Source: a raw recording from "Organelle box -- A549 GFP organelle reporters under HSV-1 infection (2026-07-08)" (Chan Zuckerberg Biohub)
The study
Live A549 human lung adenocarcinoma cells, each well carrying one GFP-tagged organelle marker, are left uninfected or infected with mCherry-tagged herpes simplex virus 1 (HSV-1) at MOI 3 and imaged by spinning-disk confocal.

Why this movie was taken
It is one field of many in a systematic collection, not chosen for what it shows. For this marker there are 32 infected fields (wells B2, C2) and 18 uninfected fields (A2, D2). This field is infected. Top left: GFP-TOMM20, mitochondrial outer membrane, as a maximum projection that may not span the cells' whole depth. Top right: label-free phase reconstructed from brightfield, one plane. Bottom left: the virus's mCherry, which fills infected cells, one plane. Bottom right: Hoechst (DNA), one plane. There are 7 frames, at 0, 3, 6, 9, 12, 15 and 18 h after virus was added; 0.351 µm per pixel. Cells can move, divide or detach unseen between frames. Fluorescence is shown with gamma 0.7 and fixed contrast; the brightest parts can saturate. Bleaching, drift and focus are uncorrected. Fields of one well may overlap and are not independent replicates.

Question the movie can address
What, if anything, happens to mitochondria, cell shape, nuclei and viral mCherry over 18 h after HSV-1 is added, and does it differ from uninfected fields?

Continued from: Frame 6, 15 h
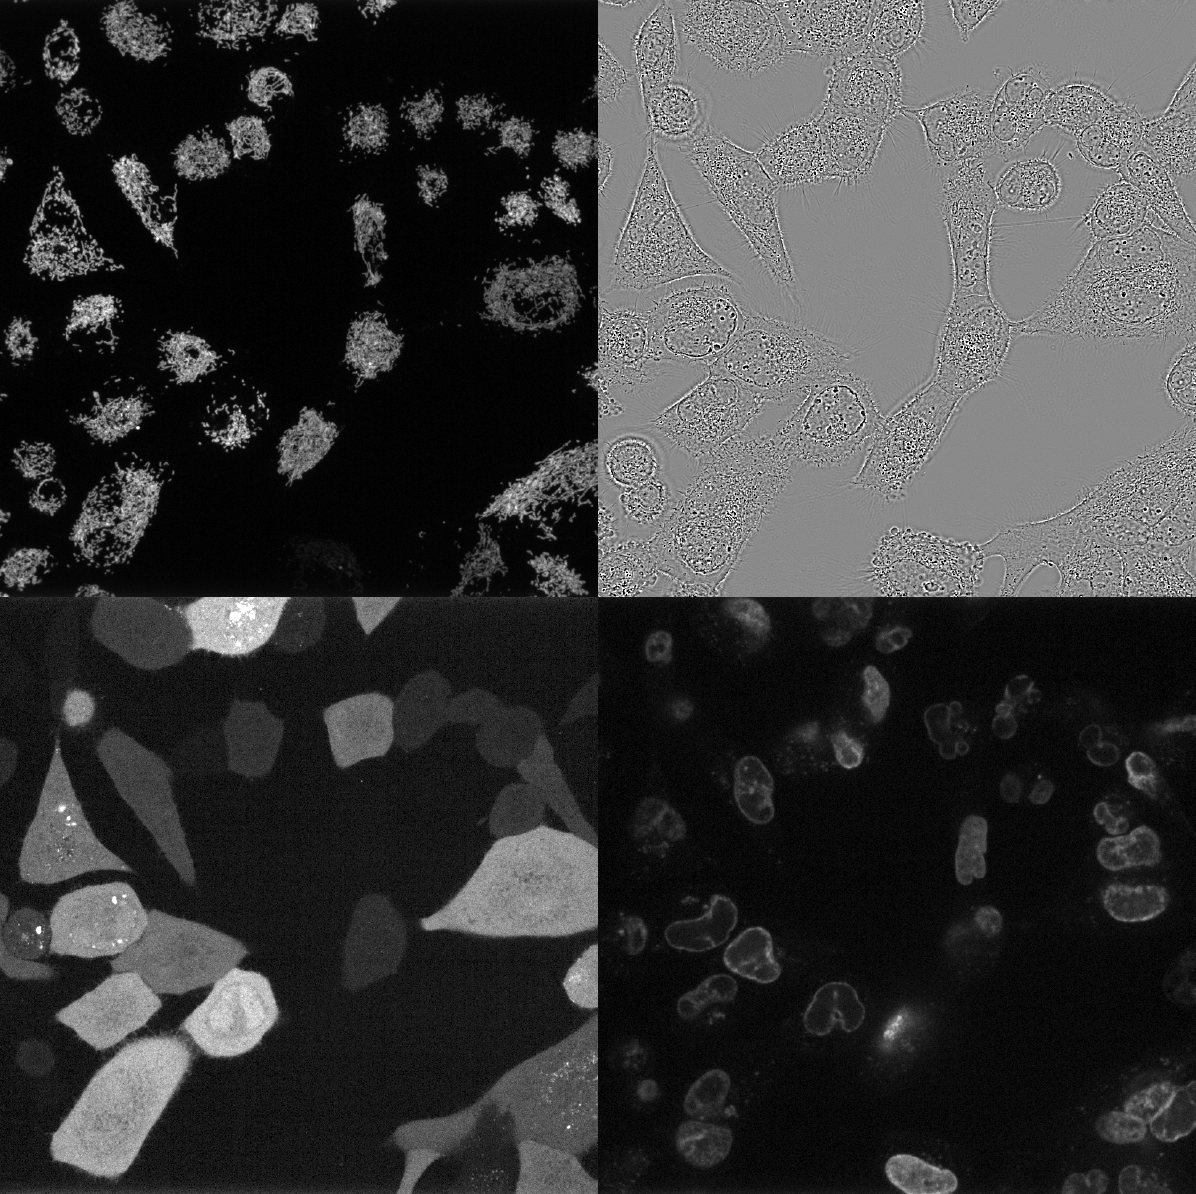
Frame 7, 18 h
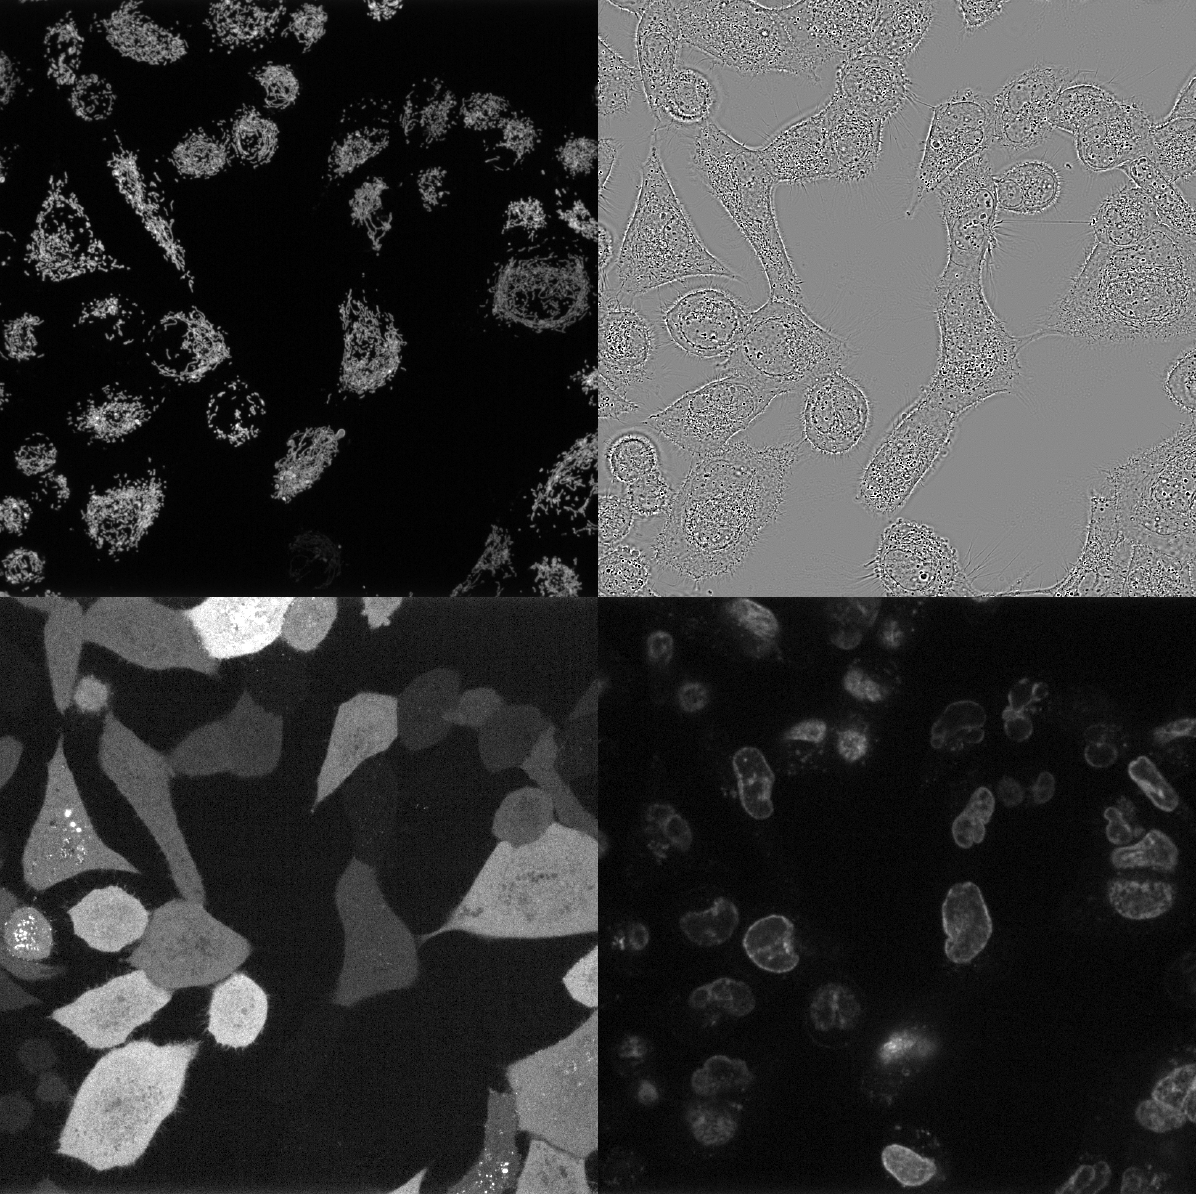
Infection is now producing late rounding in some cells, while viral expression still starts or climbs in others. The lower-left cell with the heart-shaped nucleus shrinks and rounds, leaving short retraction fibres; its mitochondria leave the nuclear notch and form a sparse ring of short pieces. Its nucleus looks smaller and patchier, but rounding probably moved the empty interior and rim out of focus. A strongly positive neighbour also rounds, losing its mCherry clusters from this plane, so lost puncta need not mean release.

Not every infected cell follows this course. As its mCherry rises, the central cell respreads, its nucleus flattens back into view and its mitochondria loosen into threads, so early infection still allows spreading. Its lower neighbour, dark until now, is barely above background and may only be starting expression. The fused right-hand body keeps its filaments, whereas the low-GFP cell rounds with long threads yet stays near background in mCherry.

Cell cover has fallen from about 88% of the field at 0 h to about 72%, whereas uninfected fields spread, divide and nearly close over the same 18 h, with evenly textured nuclei and no comparable late shortening of mitochondria. Retraction is therefore an effect of infection on the culture, even though it does not follow mCherry cell by cell. Nuclear remodelling and fragmentation track infection best in some strongly positive cells.

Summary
A549 cells spread and position their mitochondria through adhesions and microtubules, which HSV-1 can remodel while replicating its DNA in the nucleus. At 0 h and 3 h the cells showed no viral mCherry; many nuclei were already lobed and many mitochondria perinuclear. At 6 h mCherry first appeared, in one upper-left cell and across a pair of right-hand cells, as neighbours retracted. By 9 h expression was clear but uneven, the monolayer had opened, and mitochondria had lengthened into threads and loops. From 6 to 15 h neighbouring cells probably fused at three places, pooling mCherry, mitochondria and nuclei. From 12 to 15 h most cells became positive, chromatin thinned inside nuclei and outlined their rims, consistent with enlarging replication compartments, and several cells' mitochondria shortened into rods. At 18 h some strongly positive cells rounded, whereas the newly positive central cell respread. A few cells stayed near background, so infection, or its detection, was highly asynchronous.

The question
Yes, with limits. Viral mCherry appears from 6 h and spreads through most cells by 18 h; it stays absent in uninfected fields. Cell cover falls from about 88% to 72% here, and falls in two other infected fields, but rises to 96 to 100% in three uninfected ones, so retraction is an infection effect even though it includes mCherry-dark cells. Nuclear rims differ clearly: at 15 to 18 h in-focus nuclei have rims about twice as bright as their interiors here, against about 1.2 to 1.4 times in uninfected fields. A second infected well shows this more weakly, and focus and earlier lobing complicate some nuclei. Mitochondria lengthen by 6 to 9 h and then shorten by 18 h in all three infected fields, with no such sequence in uninfected ones. The final shortening is modest and not universal; HSV-1 has been reported to fragment mitochondria in human THP-1 cells (PMC8609356). Total GFP-TOMM20 signal drops by nearly half while it rises in uninfected fields, but cell loss and depth sampling may contribute. Fields in a well are not replicates, so these contrasts rest on two wells per condition.

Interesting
1. Lobed nuclei appear to fill out during infection. The trilobed nucleus becomes heart-shaped by 15 h, and a many-lobed nucleus at upper right seems smoother at 18 h. Replication compartments may merge across lobes, or the lamina may loosen. Confidence is moderate for the first and low for the second; three-dimensional imaging of lamin and viral ICP8, with a viral polymerase inhibitor, would test this.

2. Two cells with bright nuclei at 0 h, the lower neighbour and the low-GFP cell, are among the last to express. The first becomes barely positive at 18 h and the second stays near background. They may have been infected late, be delaying expression, or differ in cell-cycle state or DNA content. Confidence is high that they lag, low on why; staining for ICP4 and viral genomes, plus measured DNA content, would discriminate.

3. Cells probably fuse: the right-hand pair by 6 to 9 h, a lower-left pair by 12 h, and a third nucleus joining a lower-right body by 15 h. Fusion is reported to be rare in HSV-1 infections (PMC5962101), so this virus or host may favour it. It would carry mCherry into cells that had not expressed it, and the right-hand body still keeps filaments through 18 h. Confidence is fairly high, since mCherry, mitochondria and nuclei all pool, but overlap is not excluded; membrane labels or mixing of two cytoplasmic colours would test it.

